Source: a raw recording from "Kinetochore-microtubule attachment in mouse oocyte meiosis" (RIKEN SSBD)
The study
The authors ask how the stability of attachments between kinetochores and microtubules is regulated in space and time during meiosis I in mouse oocytes, looking at Aurora B/C kinases, the phosphatase PP2A and bivalent stretching.

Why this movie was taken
It is one of several recordings of oocytes expressing different PP2A regulatory subunits (B55, B56 or PR72), apparently made to compare where they localise; that purpose is inferred. This oocyte expresses B55 (by the folder name) fused to three mEGFPs. Left panel: confocal fluorescence, a maximum projection of 17 planes 1.5 µm apart; green is the B55 fusion, magenta is H2B-mCherry (chromosomes). Right panel: transmitted light, middle plane only. Kinetochores and microtubules have no marker of their own. Field 30 µm, 0.068 µm per pixel; 56 frames about 15 min apart, 0 to 824.3 min; 4 missing frames are black. No treatment is stated, and the stage at the first frame is not recorded. Jumps of the whole field are probably re-centring. Images are smoothed, gamma 0.8, with fixed contrast per channel, so a weak channel can show mostly background; bleaching is uncorrected. Projection hides depth. The recording was not chosen for what it shows and may be uneventful.

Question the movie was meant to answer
Where is the B55 fusion in the oocyte relative to the chromosomes, and does this change over time?

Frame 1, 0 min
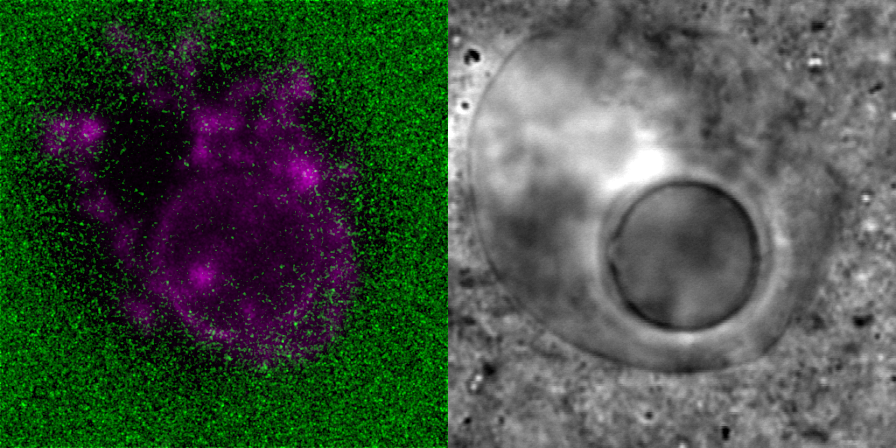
This mouse oocyte is still in prophase I arrest, with its nucleus, the germinal vesicle, intact. Transmitted light shows a smooth nuclear envelope about 24 µm across, within granular cytoplasm, and one large, round nucleolus about 10 µm wide. H2B-mCherry marks chromatin strands spreading through the nucleoplasm and partly wrapping the nucleolus; its brightest spots are probably clustered pericentromeric heterochromatin. Chromatin gathered around the nucleolus is typical of oocytes close to full growth, though here the enclosure looks incomplete.

In such oocytes, Cdk1 activation normally breaks down the envelope and condenses the chromosomes into bivalents, whose kinetochores are then captured by spindle microtubules. Aurora B/C phosphorylation destabilises these attachments, while PP2A can oppose it. PP2A's regulatory subunit helps set where the enzyme acts: in other work B56 family members are recruited to centromeres and kinetochores, whereas B55 is better known for reversing Cdk1 phosphorylations. The movie asks where B55 goes.

For now the B55 fusion is cytoplasmic and largely excluded from the nucleus: its signal fills the surroundings and drops sharply at the germinal vesicle, with no enrichment on chromatin. The sparse specks over the nucleus are probably noise or projected cytoplasm. An intact envelope would keep most B55 from the chromosomes, so breakdown will be the informative test.

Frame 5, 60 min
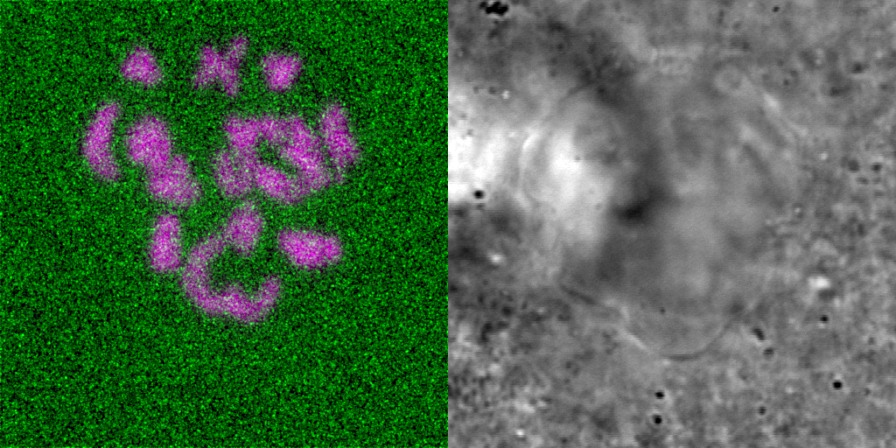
The oocyte has resumed meiosis: its germinal vesicle has broken down and the chromatin has condensed. At 15 min the nucleolus was intact and B55 still excluded. By 60 min the nucleolus has dissolved, and only faint, curved outlines, probably envelope remnants, border a clear zone that organelles have not yet filled. Breakdown fell in the unrecorded gap between these times. The oocyte was therefore probably already leaving arrest at the start. Rising Cdk1 activity normally drives these changes by phosphorylating lamins, nuclear pores and condensins.

H2B-mCherry now marks compact, brighter bodies, some still clustered or in arcs. These are presumably bivalents, though fewer than the expected 20 can be resolved.

B55 now fills the former nuclear space at about its cytoplasmic level, so the envelope was the main barrier. B55 shows no clear enrichment on the chromosomes and no centromere-like spots, although weak binding could be hidden by the noisy diffuse signal and the projection.

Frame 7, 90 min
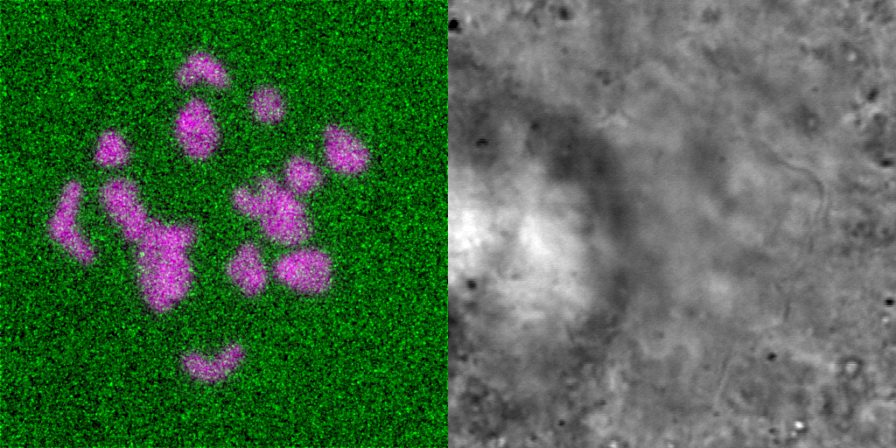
The oocyte is finishing chromosome condensation and dismantling what is left of its nuclear envelope. The H2B-mCherry cluster that formed a ring at 60 min opens by 75 min and tightens into compact bodies by 90 min. The curved chromatin arc first stretches into a strand, then resolves into a thick cluster and one body about 3 µm away. Condensin-driven compaction, with loss of old contacts around the nucleolus, could explain this, and early microtubule forces may help pull neighbours apart. Bivalents overlapping in projection probably still hide the full count.

A lobed envelope outline persists at 75 min but is reduced to short, thin remnants by 90 min. The chromosomes remain scattered over about 20 µm, slightly wider than before, so they have not gathered into an equatorial belt or plate. Any spindle assembly is therefore probably early, though microtubules are unmarked.

B55 stays diffuse throughout, with no detectable recruitment to chromosomes as they condense.

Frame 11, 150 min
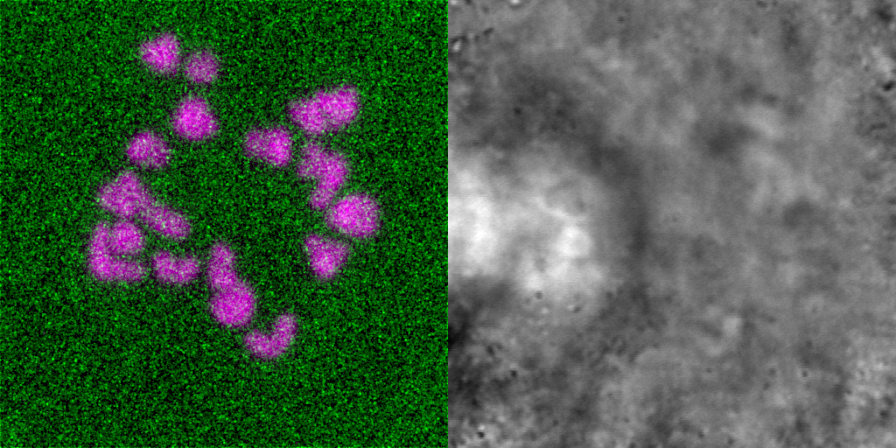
The oocyte has moved into early prometaphase I, and its bivalents are probably being sorted around a growing microtubule mass. At 90 min clustered chromosomes still lay near the middle of the group. By 150 min the groups on either side have separated further, leaving a ring around a chromosome-free centre roughly 7 µm wide, while the bent bivalent that lay outside the cluster at 105 min has joined its neighbours. In other work on mouse oocytes, bivalents move along the surface of the microtubule mass to the rim of the future equator and form a prometaphase belt [PMC12457643]. This ring could be such a belt seen nearly end-on, but without a microtubule marker that remains a guess. The group still spans about 20 µm, so the arrangement is not yet compact.

Fused clusters have resolved into nearly 18 bodies, close to the expected 20, and the thin envelope remnants are no longer visible by 105 min.

B55 remains unrecruited to bivalents. Its signal at the ring's centre matches the periphery, so nothing yet shows displacement by a forming spindle. Its overall level has fallen by about a fifth since 90 min while H2B-mCherry has not; bleaching of mEGFP, protein turnover or a change in depth could each explain that.

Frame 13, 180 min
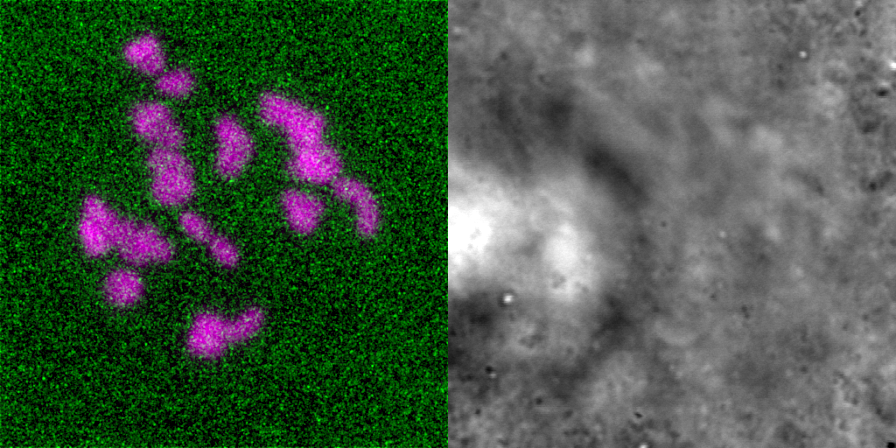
The bivalents are still being rearranged in prometaphase I, and some may now be coming under tension. At 165 min the ring around the chromosome-free centre was still recognisable. By 180 min it has broken up: bodies from its sides have moved inward, and one narrow, two-lobed body about 5 µm long lies near the middle. It could be a single bivalent stretched by microtubules pulling its homologous kinetochores apart, or two neighbours end to end. Several other bodies, though not all, lengthen along a similar diagonal, as expected if a spindle axis is emerging.

The quick loss of the ring weakens the idea of a stable belt seen end-on, although a rotating spindle would also change the view. The group still spans about 20 µm, so there is no metaphase plate.

B55 remains unrecruited to chromosomes. Its dimmest patch lies to one side of the group's middle, while the centre is no dimmer than the periphery, so this gives no support for displacement by a spindle. The signal keeps fading everywhere and is now about a third below its 90 min level; the smooth, field-wide fall fits bleaching, turnover or deeper imaging better than movement to a new site.

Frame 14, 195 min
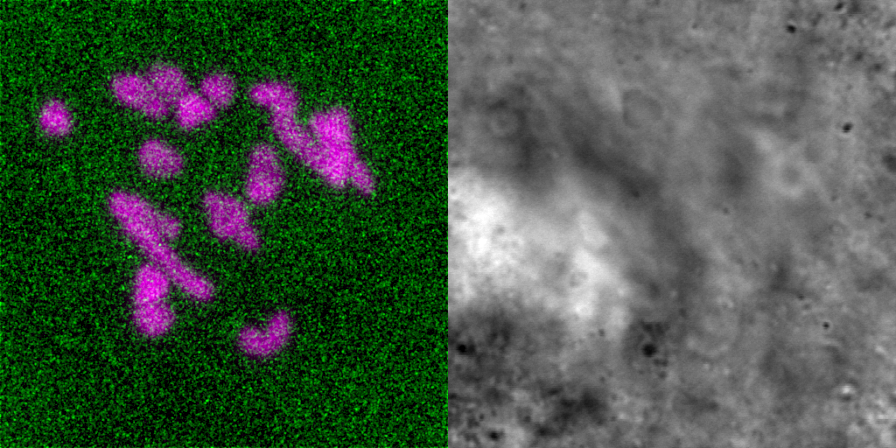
The bivalents are still being moved and reoriented in prometaphase I, more likely by changing microtubule contacts than by settled, balanced attachments. The shared diagonal first suggested at 180 min is now clearer: a narrow rod about 9 µm long, the chromosomes of the opposite cluster and a tapered central body all lie roughly parallel to it. This supports an emerging spindle axis with pulling along it. The rod is probably two or more bivalents end to end, since it is long for one, though extreme stretching cannot be excluded. The two-lobed body seen at 180 min cannot be traced with certainty across the 15 min gap.

Alignment remains incomplete. A compact, rounded body now lies about 4 µm outside its nearest neighbours, and the group still spans 20-22 µm. That body may lack bipolar tension, or may be a bivalent viewed end-on.

B55 stays diffuse, with no chromosome or centromere-like enrichment. The gaps among the chromosomes are as bright as the surrounding cytoplasm, so there is still no sign of depletion there.

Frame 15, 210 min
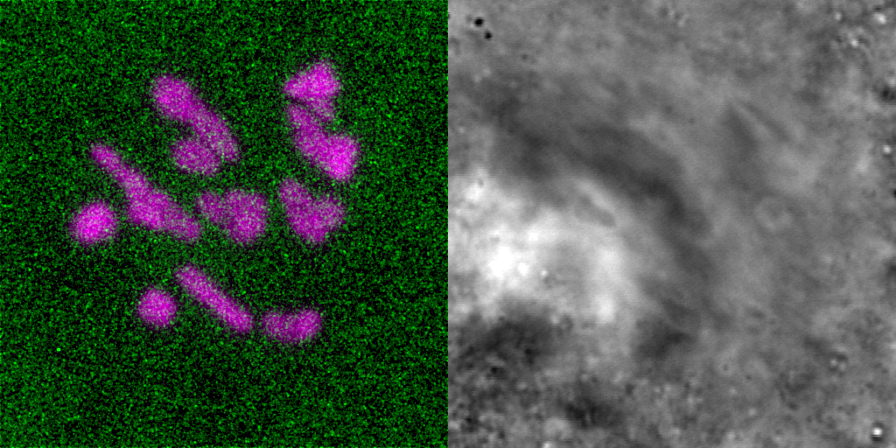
More bivalents are now probably being pulled along a common axis, as expected when homologous kinetochores begin to engage opposite sides of the spindle. By 210 min several separated bodies lie along the diagonal seen at 195 min. They include a slender rod about 6.5 µm long, plausible for one stretched bivalent, and a body about 9.5 µm long with tapered ends and a thick middle. Kinetochores pulling outward while chiasmata hold the arms together could produce that second shape, but overlapping bivalents could too.

Biorientation is probably incomplete: at least two bodies remain compact and round, either untensed or viewed end-on. The outlier of 195 min is no longer isolated, though its identity cannot be followed through so much rearrangement. The group has drawn in slightly, to about 19 µm, but no plate has formed.

B55 still shows no recruitment to the chromosomes or their tips, so the apparent stretching is not accompanied by detectable B55 accumulation.

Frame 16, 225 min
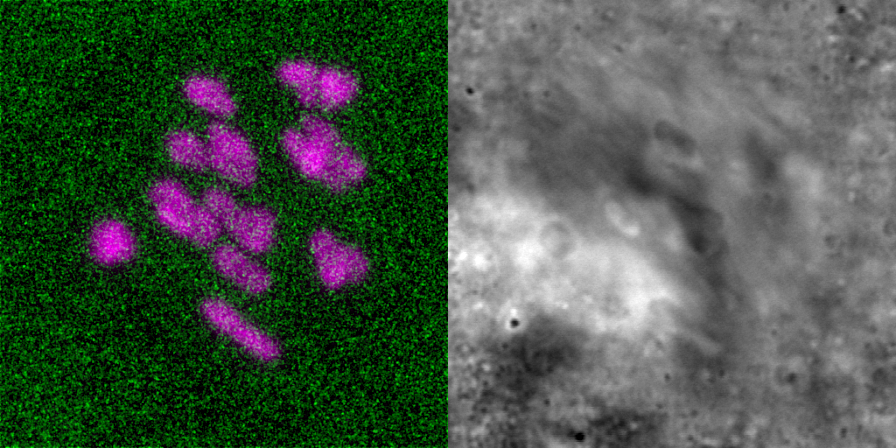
The bivalents are gaining a common orientation and beginning to congress: most now lie parallel along the diagonal axis first suspected at 180 min, many as separate bodies about 3-5 µm long, and their centres have drawn in along that axis from about 20 µm at 195 min to about 15 µm. This fits more homologue pairs being pulled toward opposite spindle poles and moving toward the middle of the spindle, with unstable attachments still being corrected. Bodies on the near side have gathered into a loose column, and the slender rod still measures about 6.5 µm, so sustained tension on one bivalent is plausible. The 9.5 µm tapered body is no longer recognisable and shorter bodies lie near its former place; it was probably several overlapping bivalents, or its stretch has relaxed.

Congression remains incomplete: the spread is still far too wide for a plate, and a compact, round body, likely the one seen at that edge at 210 min, lies about 3 µm outside its neighbours. It may lack bipolar tension, or be seen end-on.

B55 remains diffuse, with no enrichment on aligned, stretched or outlying chromosomes.

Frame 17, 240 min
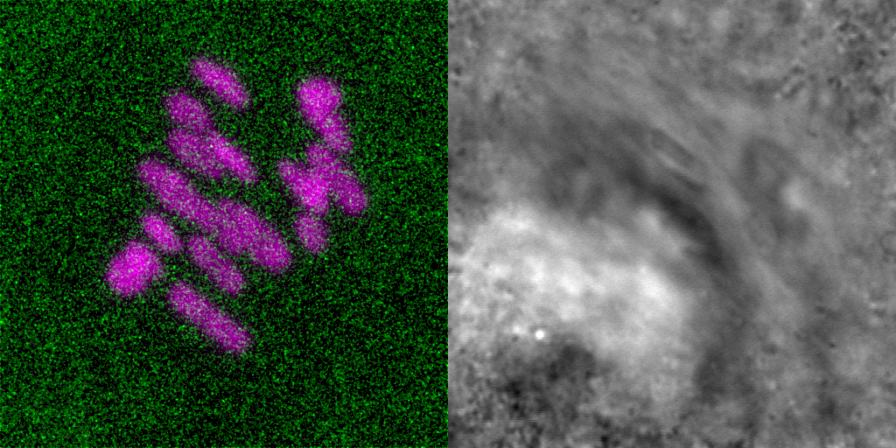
The oocyte's bivalents are coming under more consistent bipolar pull, while alignment at the equator still lags. Bodies that were stubby at 225 min are now narrower and longer along the shared diagonal: the one at the far edge goes from about 4.4 to 5 µm and thins, and the slender rod reaches roughly 7 µm. Kinetochores of paired homologues pulling apart against their chiasmata would produce this shape. The central body, nearly 13 µm long, is surely several bivalents overlapping end to end. Transmitted light shows fine streaks along the same axis in the organelle-poor zone, which supports an unmarked spindle there.

Congression is modest: body centres now spread over about 12 µm along the axis instead of 14. The compact outlier, probably the same body, has rejoined its neighbours but remains rounded, so it may still lack bipolar tension or lie end-on.

B55 remains diffuse, with no recruitment to the stretched bivalents or their tips.

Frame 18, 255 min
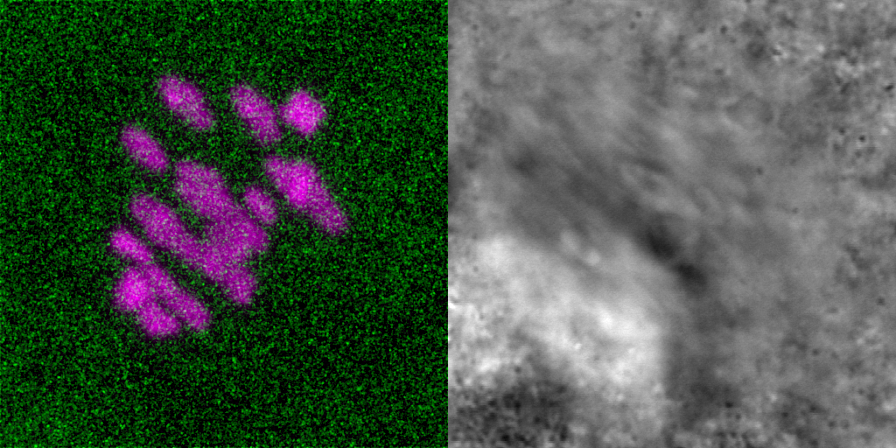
The bivalents are still under an apparently shared bipolar pull, but they are exchanging positions more than converging on the equator. The crossed, crowded chromosomes of the column seen at 240 min have opened into separate bodies, now mostly parallel to the presumed spindle axis. The long central body has become a fork about 11 µm long, which supports the reading that it is several overlapping bivalents. Body centres remain spread over about 11-12 µm along the axis, so congression has gained little and no plate has formed. Continued making, breaking and correction of microtubule attachments probably underlies this reshuffling.

A slender body near the lower rounded one is about 6 µm long; if it is the earlier 7 µm rod, its tension may have eased. Rounded bodies persist on both flanks, either untensed or viewed end-on. Streaks along the axis remain in the organelle-poor zone, consistent with a spindle.

B55 remains diffuse, with no detectable enrichment on stretched or rounded bivalents.

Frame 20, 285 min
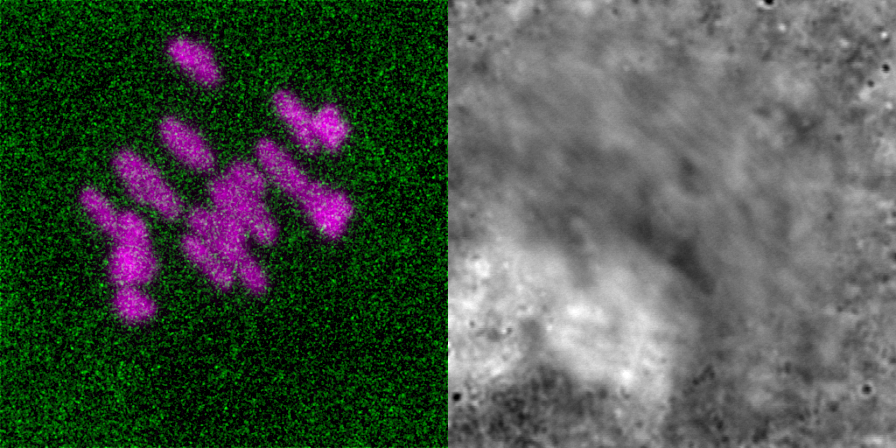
The bivalents keep a shared bipolar orientation but still fail to congress, with chromosomes apparently moving along the presumed spindle axis both toward and away from the middle. By 270 min the fork had opened into two near-parallel tracks, the longer about 10.5 µm; by 285 min this had given way to a compact central cluster and a separate body about 6 µm long. That confirms the fork was several overlapping bivalents. Meanwhile the bivalent nearest one end of the axis has been left about 5.5 µm from its closest neighbour, and body centres spread over roughly 13 µm instead of 11-12. It is elongated along the axis, so it may be under tension yet unevenly pulled. Continued attachment turnover would explain such reshuffling, though spindle tilt could also change the spread.

Rounded, bright bodies persist on both flanks, untensed or end-on.

B55 remains diffuse, with no enrichment on central, stretched or outlying bivalents.

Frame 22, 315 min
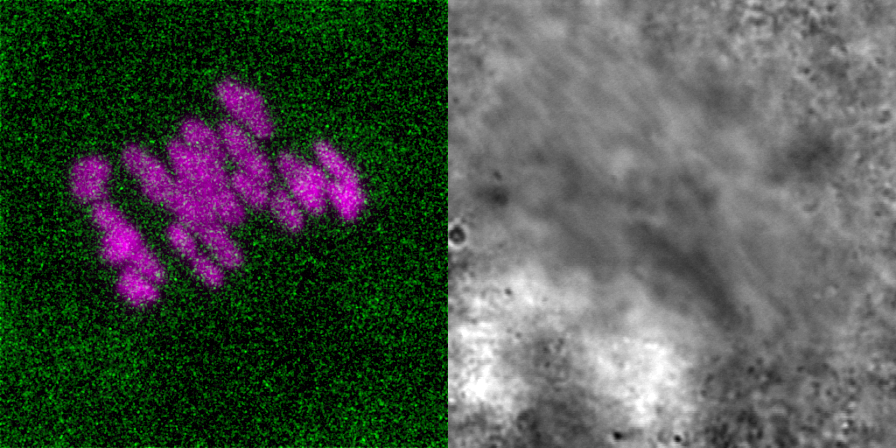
The bivalents move toward the equator again, reversing the slippage of the previous half hour. Their centres spread over about 13-14 µm along the presumed spindle axis at 285 min and 10-12 µm at 315 min, forming a loose band about 16 µm wide across that axis. This is a smaller gain than the narrowing before 255 min and restores roughly the width reached then. The bivalent stranded near one end is probably the one that closed most of its 5.5 µm gap within 15 min and then stayed beside its neighbours. This suggests that its attachments became more evenly balanced, or that it was carried inward laterally along microtubules.

Most bodies remain elongated along the axis, as expected for bipolar tension, and fine parallel streaks persist in transmitted light. Alignment is incomplete: rounded or bright bodies remain at the flanks, and a rounded one lies displaced from the band's middle. Overlap still hides individual bivalents at the centre.

B55 does not accumulate on chromosomes as they congress. It looks slightly dimmer in the smooth, organelle-poor zone than in granular cytoplasm, which would fit partial displacement by a spindle, though gaps between the chromosomes are as bright as the surroundings.

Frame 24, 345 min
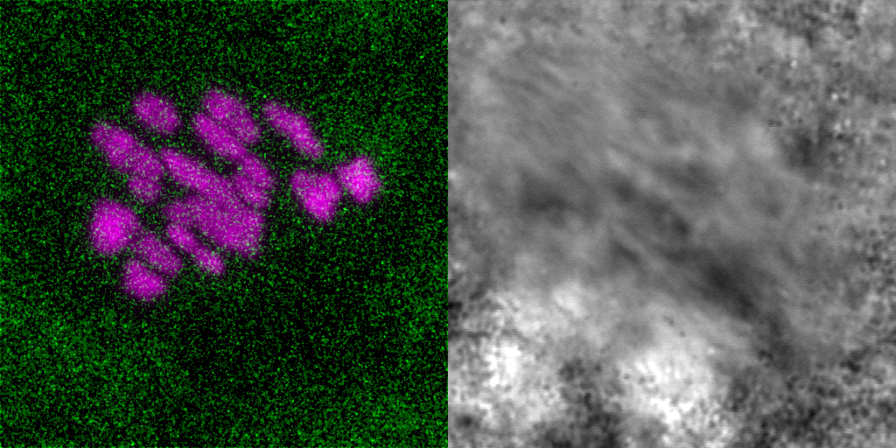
The bivalents do not consolidate their move toward the equator; they remain tensed but are again exchanging places along the presumed spindle axis. Their centres spread over about 11-12 µm at 330 min and 12-13 µm at 345 min, so congression has stalled or slightly reversed, though a tilting spindle could contribute. An oval body at one end now lies clear of its neighbours, and gaps have opened through the central mass.

A narrow, two-lobed body near the lower centre, 5-6 µm long with a waist, is the most plausible single stretched bivalent: homologues pulled apart, joined by chiasmata. The most compact, bright bodies stay on the flanks, possibly poorly tensed or seen end-on. In other work on mouse oocytes, chromosomes in the inner part of the spindle equator stretch earlier than those at its rim [PMC12457643], which fits this arrangement. Ongoing attachment turnover could explain the mixture of tension and poor alignment.

B55 remains unrecruited to stretched or compact bivalents. It is now about a quarter dimmer in the streaked, organelle-poor region than in granular cytoplasm, which fits partial exclusion by a spindle, though the refractile mass beside the chromosomes could also shade part of it.

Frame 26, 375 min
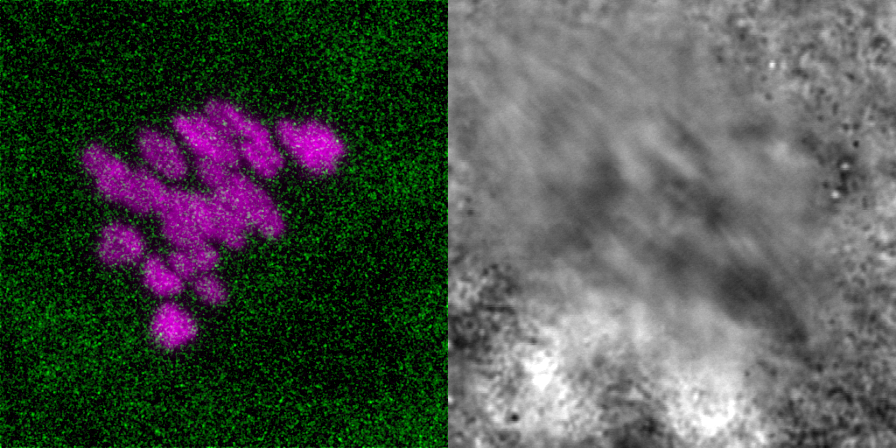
The bivalents resume their move toward the equator, but only late in this interval. At 360 min they are still dispersed, with centres spread over about 13 µm along the presumed spindle axis; by 375 min this narrows to about 10.5 µm, the tightest grouping so far. The body at one edge, isolated by about 4.5 µm at 360 min, is probably the one now bright and touching a neighbour, and the oval body that lay clear at one end has been drawn in. Such quick reversals suggest that attachments are still being remade rather than locked, although spindle rotation could contribute.

Alignment remains incomplete. The band is still about 15 µm wide across the axis, and a bright, rounded body on the other flank now sits about 3.5 µm outside it, poorly tensed or seen end-on. Most other separable bivalents stay elongated along the axis, while central overlap hides their number.

B55 shows no chromosome enrichment. Its dimmer zone now takes in the gaps between the chromosomes as well as the streaked region, as expected if a spindle partly excludes it.

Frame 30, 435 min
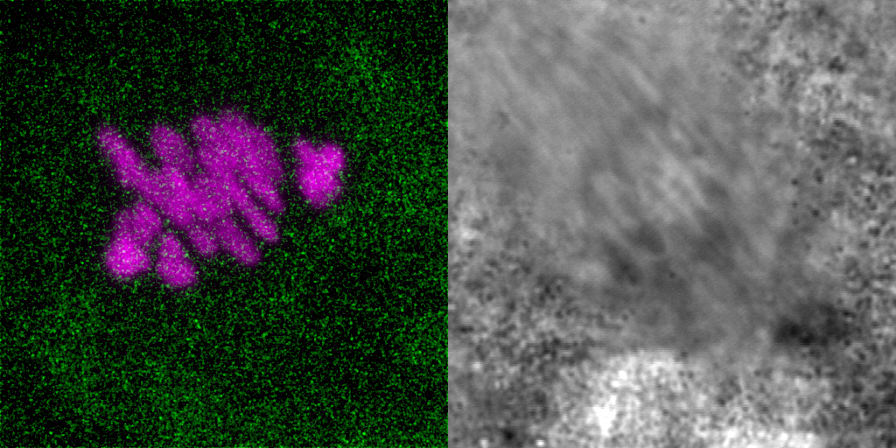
The bivalents hold a more persistent, though still loose, equatorial band, with most under apparent bipolar tension. The rounded body displaced at 375 min reaches its neighbours by 390 min and stays with them, as expected if microtubules drew it in and its attachments then balanced better. Centres spread over about 7-11 µm along the presumed spindle axis, ending near 9.5 µm; that wavering suggests attachments are still adjusting, though tilt could contribute.

Slender bivalents lie nearly parallel on one side of the band, including one about 5 µm long and 1.5 µm wide, a shape consistent with homologues pulled apart against chiasmata. Clearer parallel streaks support a well-ordered spindle. About six and a half hours after breakdown, no homologues have visibly separated.

The bright mass on the far flank splits into two bodies at 420 min and merges again by 435 min, so it is probably two overlapping bivalents. It remains outside the main band.

B55 shows no chromosome enrichment, and in the streaked zone it is about a third dimmer than in granular cytoplasm. Across the whole field its signal has dropped to well under half its 90 min level, while H2B-mCherry has barely changed. That slow loss could be bleaching of mEGFP, turnover of the fusion or a change in imaging depth.

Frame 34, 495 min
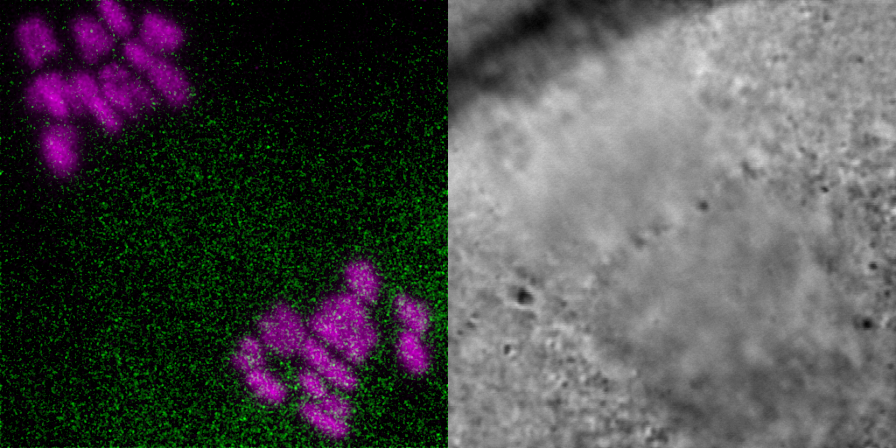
The oocyte has entered anaphase I: between 480 and 495 min its homologues separated into two groups about 23 µm apart. They moved along the diagonal axis inferred earlier, confirming it as the division axis, at an average of at least 1.5 µm/min. Before this, up to 480 min, slender bivalents still lay parallel in a loose band, and the far-flank bodies joined it and lengthened, suggesting better tension. The oocyte therefore divided without a tight plate. Normally APC/C triggers securin and cyclin B destruction, and separase then cuts arm cohesin, releasing chiasmata.

No chromosome lags between the groups, though a pair of bodies lies slightly apart on one flank. About ten bodies resolve in each group, probably because of overlap and the cropped field; equal segregation cannot be judged. The outer group sits at the oocyte edge, as expected for polar body formation, but no furrow is visible.

B55 remains diffuse, without chromosome or midzone enrichment. Its near absence around the outer group may reflect scarce cytoplasm there.

